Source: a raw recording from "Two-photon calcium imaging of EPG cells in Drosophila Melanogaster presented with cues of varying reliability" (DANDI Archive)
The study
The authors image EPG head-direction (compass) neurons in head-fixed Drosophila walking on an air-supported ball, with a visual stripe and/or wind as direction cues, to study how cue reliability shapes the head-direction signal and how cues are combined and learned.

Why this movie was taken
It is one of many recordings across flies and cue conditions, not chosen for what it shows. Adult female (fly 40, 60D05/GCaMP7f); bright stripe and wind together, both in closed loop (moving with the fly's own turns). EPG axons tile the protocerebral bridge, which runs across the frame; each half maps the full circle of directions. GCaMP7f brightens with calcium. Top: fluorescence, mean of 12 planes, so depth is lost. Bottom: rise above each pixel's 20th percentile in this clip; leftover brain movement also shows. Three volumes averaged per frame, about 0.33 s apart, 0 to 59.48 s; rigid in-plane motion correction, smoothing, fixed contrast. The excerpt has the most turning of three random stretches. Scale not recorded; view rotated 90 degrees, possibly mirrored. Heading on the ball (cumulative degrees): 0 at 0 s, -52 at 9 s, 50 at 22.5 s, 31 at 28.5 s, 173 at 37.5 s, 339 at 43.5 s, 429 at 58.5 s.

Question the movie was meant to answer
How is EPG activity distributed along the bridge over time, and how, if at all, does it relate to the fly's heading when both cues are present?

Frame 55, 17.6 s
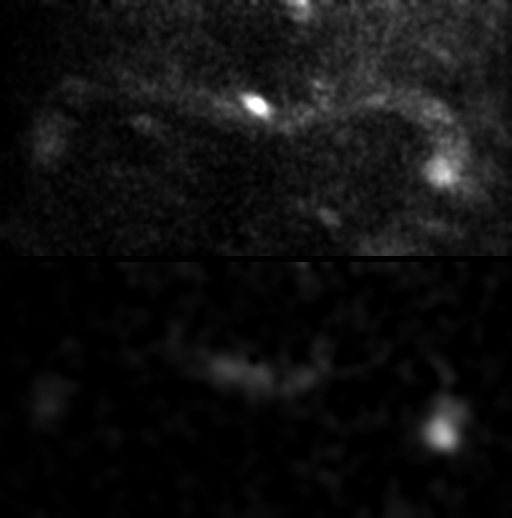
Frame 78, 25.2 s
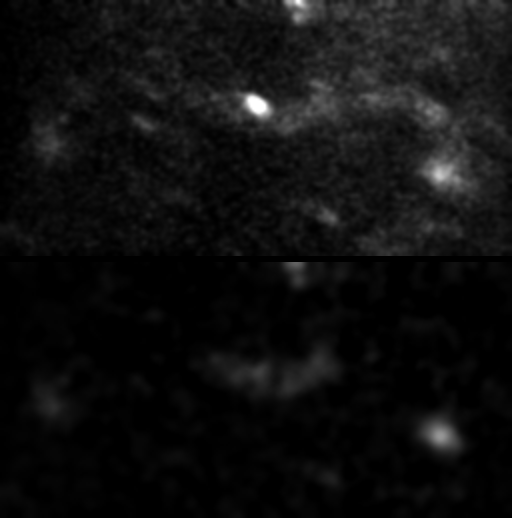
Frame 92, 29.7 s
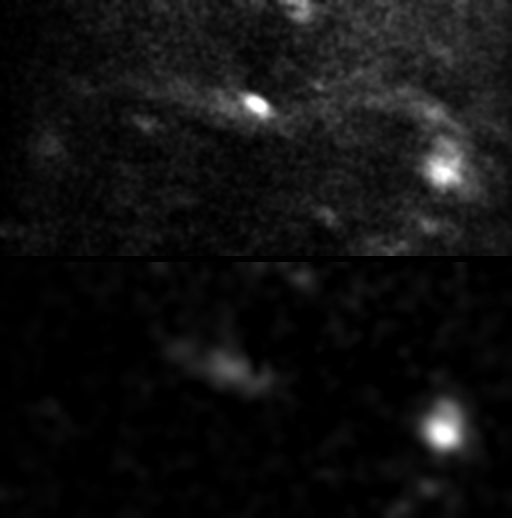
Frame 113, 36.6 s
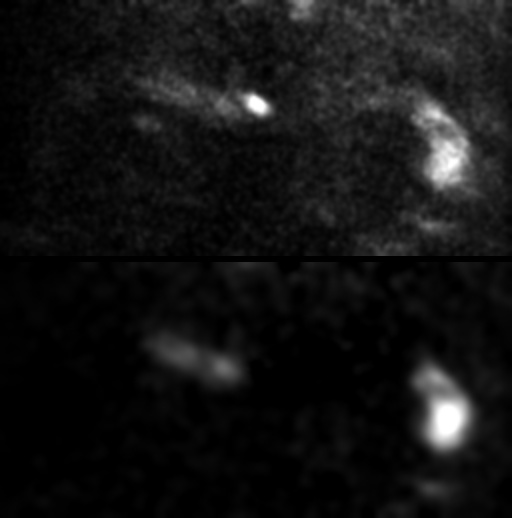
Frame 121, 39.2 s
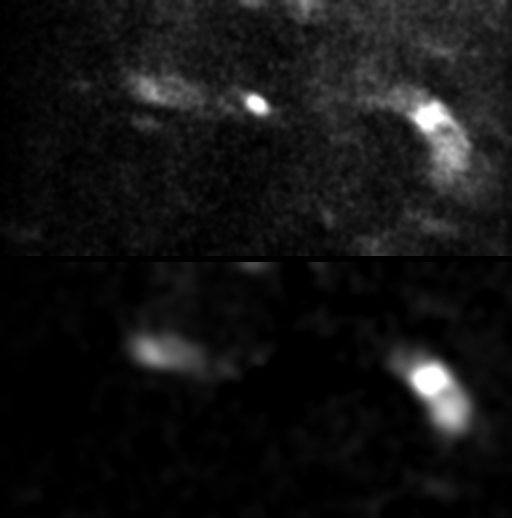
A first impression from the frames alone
EPG activity differs at matched heading depending on turn history: a trailing shoulder remains after the fast turn ends. Seen: at 13.4 s (heading about -26 degrees, reached by a small negative turn) the stronger half holds two strong patches, with the medial one leading. At 45.1 s heading is 338 degrees, or -22 on the circle, reached by a long positive turn. The same zone now holds three dimmer patches: the trailing lateral one persists and the medial one is only about level with the central one. The difference lasts over a second after heading stops changing, and the notes find the gap closes only as the bump fades by 46.7 s. Inference: the lag of half to one glomerulus may be partly incomplete clearing of trailing EPGs (a broad, skewed bump) and not a rigid shift. That would be hysteresis, or reduced gain in fast turns later corrected by cues. GCaMP7f decay is too quick to hold a shoulder this long. Limits: one comparison, amplitude also differs, and the fit of bump to heading is loose.

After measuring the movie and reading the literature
Compass bump displaced after a turn, little tail
After one long turn the fly's compass signal sat about 20-40 degrees behind where it was at the same heading earlier; most of this is the whole signal being displaced and fading, with at most a small leftover on the trailing side.

EPG neurons carry the fly's heading as a bump of activity, shown once in each half of the bridge. The first reader compared two moments at nearly equal heading and saw, after a long positive turn, a weaker medial patch and a remaining lateral one.

Limits first. This is one event in one clip chosen for turning. Heading is sampled every 1.5 s, the image averages 12 planes and three volumes, and depth movement is uncorrected. Averaging over 0.33 s cannot hold a pattern for over a second, but projection or baseline error could make a small residue.

The observation holds. Central/medial is 0.55-0.69 at frames 41-43 and 0.93 at frame 139, with lateral/central rising from about 0.4 to 0.63. Frame 139 misfits scaled frame 42 by 16 units, against 7 for its own neighbours, and the weaker half agrees.

The reading as a shoulder left by the turn mostly fails. At frames 27-29, after a negative turn, the lateral patch is on the leading side, yet lateral/central is 0.50-0.61, against 0.49-0.65 at frames 134-140. Using only frames reached by negative turns as templates, the stronger half's post-turn profiles are fitted within control error in 10 of 10 frames (mean misfit 9.1, control 9.4), the weaker half's in 6 of 10 (5.8, control 5.1). The bump is thus mainly displaced, by 20-39 degrees in 7 of 7 frames, within a clip whose epoch offsets run from -37 to +38.

Some measurements go against this. A trailing-side excess of about 6 units remains in both halves (8 of 10 and 10 of 10 frames; controls near zero), roughly 4-6% of the stronger half's peak, and a single shifted template fits worse than a mixture. In four of five other movies skew correlates with recent velocity, though the window includes the turn. In pauses after turns no movie shows a clear trailing skew (0 of 5), with few events. So a small residue is open; its cause is untested.

Reduced gain in fast turns is not seen: the bump moved 158 degrees for 153 of heading in the fastest phase. The deficit arose earlier, and the bump then caught up, which suggests re-anchoring to cues but is inference. Indicator decay is too quick: simulation leaves -3 to 8 degrees of lag by frames 137-139.

The source paper measures offset variation and fits a symmetric bump; I found no turn-history analysis in the passages read. The nearest paper opened, PMC5440168, already reports low-frequency offset shifts and amplitude that follows turning speed. What is seen is mostly that, in one event.

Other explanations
1. Trailing EPGs incompletely cleared as the main cause (about 12%). For: trailing excess in both halves, 8 of 10 and 10 of 10 frames, about 4-6% of peak in the stronger half; skew-velocity r 0.23-0.41, p 0.00-0.10 in 4 of 5 other movies, though that window includes the turn. Against: the excess is far smaller than the whole 59-unit lateral patch; same patch after a negative turn; main-movie skew-velocity r 0.16, p 0.52.
2. Reduced gain in fast turns (about 5%). Against: bump +158 for heading +153 in the fastest phase.
3. Indicator decay (under 3% as main cause). Simulated with 0.3-1 s: -3 to 8 deg of lag left at frames 137-139, measured -20 to -28; jGCaMP7f half-decay 277 ms in a light-dark test.
4. Projection, depth movement or baseline (under 5% for the displacement; a real candidate for the small excess). Not tested: the clip is a mean of 12 planes and only in-plane motion was corrected.

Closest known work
PMC5440168 (opened, passages): nearest. Same: bump follows heading with some drift and larger low-frequency shifts; amplitude but not half-width varies with angular velocity. Differs: no matched-heading turn-history test seen in the passages read. Left as new: only the small trailing excess, unproven.
PMC12321575 (opened, passages): source paper; offset variability, symmetric fit.
PMC10060165 (opened, passages): indicator kinetics only.
PMC9729112, PMC11065082: not opened. PMC4704792, PMC8356802: tried, could not be opened.

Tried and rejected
Bottom panel avoided because of saturation. One script failed on syntax and was rerun. My first template match picked frames 27-33, of which 30-33 followed no or a small positive turn, so it was not independent of turn direction; replaced by negative-only templates. Positive-only templates fit about as well (9.9) and leave a larger lateral excess (10.7), which speaks against a turn-direction effect. The offset-velocity regression (negative slope in 5 of 6 movies, opposite in one) is mixed with unrelated drift and was not relied on. Amplitude correlated with recent speed in 6 of 6 (r 0.34-0.67).

